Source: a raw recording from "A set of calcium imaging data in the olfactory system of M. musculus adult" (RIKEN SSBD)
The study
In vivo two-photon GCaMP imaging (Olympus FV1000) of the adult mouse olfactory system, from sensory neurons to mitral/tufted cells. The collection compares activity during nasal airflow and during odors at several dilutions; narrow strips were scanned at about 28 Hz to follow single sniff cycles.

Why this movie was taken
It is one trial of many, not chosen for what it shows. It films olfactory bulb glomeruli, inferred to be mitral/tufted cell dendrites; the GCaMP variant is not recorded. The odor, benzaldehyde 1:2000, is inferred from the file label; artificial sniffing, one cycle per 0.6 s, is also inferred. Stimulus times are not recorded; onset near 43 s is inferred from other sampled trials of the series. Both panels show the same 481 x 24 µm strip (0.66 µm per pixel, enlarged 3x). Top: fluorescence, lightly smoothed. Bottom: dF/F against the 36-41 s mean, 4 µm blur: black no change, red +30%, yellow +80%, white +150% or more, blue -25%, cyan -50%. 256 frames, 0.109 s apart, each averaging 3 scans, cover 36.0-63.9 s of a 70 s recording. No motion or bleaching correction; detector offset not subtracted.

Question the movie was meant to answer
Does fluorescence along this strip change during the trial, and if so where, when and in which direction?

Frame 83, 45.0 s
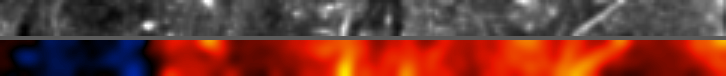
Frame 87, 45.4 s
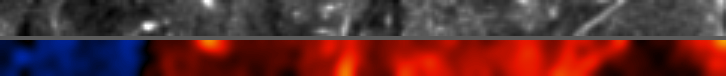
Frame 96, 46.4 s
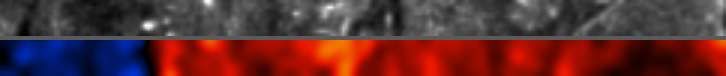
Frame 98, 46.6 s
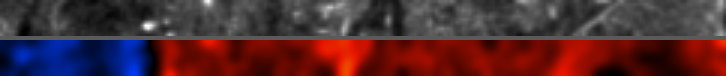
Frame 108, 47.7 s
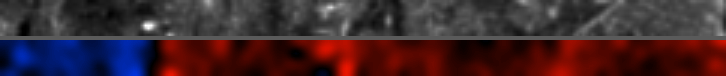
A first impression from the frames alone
Airflow-paced neuropil loses its mean calcium and its sniff rhythm together during the odor, then recovers both within 0.2 s. Seen: the far end sinks to about -10 to -12% with 0.6 s swings less than half their resting size. It holds there for about ten seconds, then crosses to about +3% at 55.7-55.8 s and pulses again at full size. The change begins slowly, over about 2 s after a +10% crest at 44.0 s, and ends fast. Known: sensory neurons respond to airflow pressure as well as odor. Inference: benzaldehyde holds down a mechanically driven channel, by antagonism or cross-adaptation in sensory neurons, presynaptic inhibition, or local inhibition. A simple dimming by 10% would not more than halve the rhythm. The odor could thus suppress the airflow signal in one domain while exciting another.

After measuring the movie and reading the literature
An odor quiets one airflow-driven bulb patch
In one trial, while benzaldehyde was apparently on, one sharply bordered patch of a mouse's olfactory bulb that normally glows in time with each artificial sniff dimmed by about a quarter, lost about two thirds of its rhythm, and recovered within one sniff after the odor presumably ended; why it did so was not tested.

Missing first: there is one odor trial, no blank or repeat, no flow record and no sensory-axon imaging, so neither repeatability nor cause can be tested.

What is seen is firm for this one event. In a strip thought to show mitral and tufted cell dendrites, the left 95 µm carries the strongest calcium rhythm, paced at the inferred 0.6 s sniff. Just after the presumed benzaldehyde onset it brightens briefly with the rest of the strip, then falls with a time constant of 0.64 s. For about nine seconds, 14 of 14 sniffs lie below the lowest of 12 resting sniffs, at about -26%. The rhythm shrinks to about a third. All 6 blocks of 12 µm inside the zone show both losses; none of 32 outside does. Between 55.6 and 55.8 s the patch returns and pulses at full size. The first reader saw a real event but understated the drop, placed its start late and called a reduced rhythm lost.

Imaging faults are unlikely: the shift is at most 0.6 µm and a bright landmark changes by 5%. Averaging three scans, the display gamma and an unknown offset cannot create it. They do change the drop's size (18-26%), but not the rhythm ratio.

The airflow trial without odor gives a useful but mixed comparison. During the flow step the patch brightens and none of 14 sniffs dips. After the step, 10 of 10 do, with the same border and a similar loss of rhythm. Raw fluorescence then nearly equals the odor level (28.0 and 29.1), but in percentage terms the post-flow drop is deeper (-36 against -26%), so a shared floor is only suggested. The same signature without odor also means it is not specific to odor.

The inference is that the patch loses airflow-paced drive during the odor. A general airflow drop is disfavoured, since 9 of 9 other rhythmic blocks stay at or above rest and keep 57-99% of their rhythm, although several are reduced. Sensory inhibition and bulb inhibition remain close rivals. The hot glomerulus fades while suppression holds, which speaks against it being the sole source; the early crest and delay speak for circuit inhibition.

The probable source paper was not readable. The nearest paper opened, PMC8059884, already reports odor-suppressed mitral/tufted glomeruli with reduced glutamate input. What remains is a clear single example in which the airflow rhythm goes down with the mean. Inagaki et al. 2020, unread, may cover the sensory version.

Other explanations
1. Bulb inhibition from excited glomeruli, about 40%. For: the nearby hot zone rises first and the patch falls about 0.5 s later. Against: hot activity falls from +32 to +12% over the odor period while the patch stays at -26, -25, -27%, and their sniff means correlate positively (0.43), not negatively. Excited glomeruli outside the strip could sustain it. Untested.
2. Sensory-level inhibition, antagonism or cross-adaptation, about 48%. For: flat block during the presumed odor period, mean and rhythm falling together, fast release with slight rebound. Against: not measured in axons; the +32% crest means the first odor sniffs were not purely inhibitory, unless spill-over or a valve transient.
3. Nasal airflow falls while the odor valve is open, about 7%. For: the same patch shows the same signature after the flow step (10 of 10 sniffs). Against: of 9 outside blocks with resting rhythm of at least 6%, none dims below rest and all keep 55-100% of their rhythm (0.57-0.99), whereas the post-flow event lowered every zone. Note that 4 of these 9 are down to 0.57-0.63, so some general rhythm reduction may exist, and odor excitation could mask a flow drop.
4. Motion or focus: shift at most 0.6 µm, landmark -5%; about 3%. A one-sided z shift is not fully excluded.
5. Haemodynamic or global dimming: about 2%; rhythm falls more than mean, recovery in 0.2 s, sharp edge.
6. Two separate losses, as the reader framed it: not needed.

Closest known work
Nearest opened: PMC8059884 (Moran et al. 2021). Same: odor-suppressed calcium responses in mitral/tufted glomeruli, often with glutamate input below baseline, attributed to reduced excitatory drive. Left as new: only that, in one patch and one trial, the airflow-paced rhythm shrinks with the mean, with a same-site airflow trial for comparison.
- PMC6597857 (opened; Short & Wachowiak 2019). Same: odor suppression of ongoing activity under artificial inhalation, visible when ongoing activity is high. Differs: single cells, sparse.
- PMC13116878 (opened). Same: glomerulus-specific basal activity partly airflow-driven, permitting graded decreases to odors. Differs: slow maps, awake mice.
- PMC7335155 (opened; Zak et al. 2020). Same: odor antagonism and some inhibitory responses in sensory neurons. Differs: mixtures, not airflow.
- PMC11908152 (opened). Same: odor-suppressed M/T glomeruli, attributed to interglomerular inhibition.
- PMC3027679 (opened) and PMC7378796 (opened). Airflow- or sniff-locked bulb activity.
- Not opened: Inagaki et al. 2020 Cell Reports (title: widespread inhibition in mouse OSNs in vivo; may cover this), Economo et al. 2016 (interglomerular inhibition).

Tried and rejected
- Motion: rejected by shift estimate with control; a first attempt failed on a library argument.
- Bleaching, saturation, clipping, repeated frames: rejected.
- Averaging: each frame averages 3 scans (0.109 s), which slightly lowers a 0.6 s rhythm equally in all periods, so it cannot create the loss; it does limit recovery timing to about 0.1 s. The gamma and offset change the size of the mean drop but not its sign, nor the rhythm ratio. The 36-63.9 s excerpt hides the first 36 s and cannot show whether such dips occur spontaneously.
- Pure multiplicative dimming: rejected (rhythm falls 69% for 26% dimming).
- 'Same absolute floor' as a firm claim: narrowed after brightness matching.
- Resting rhythm alone predicting suppression: weak outside the zone (rho -0.33), and 0 of 9 other strongly rhythmic blocks dim.
- Residual phase shift of 28 degrees: not interpreted.
- Xu et al. 2020 not available; searches ran out at a check.

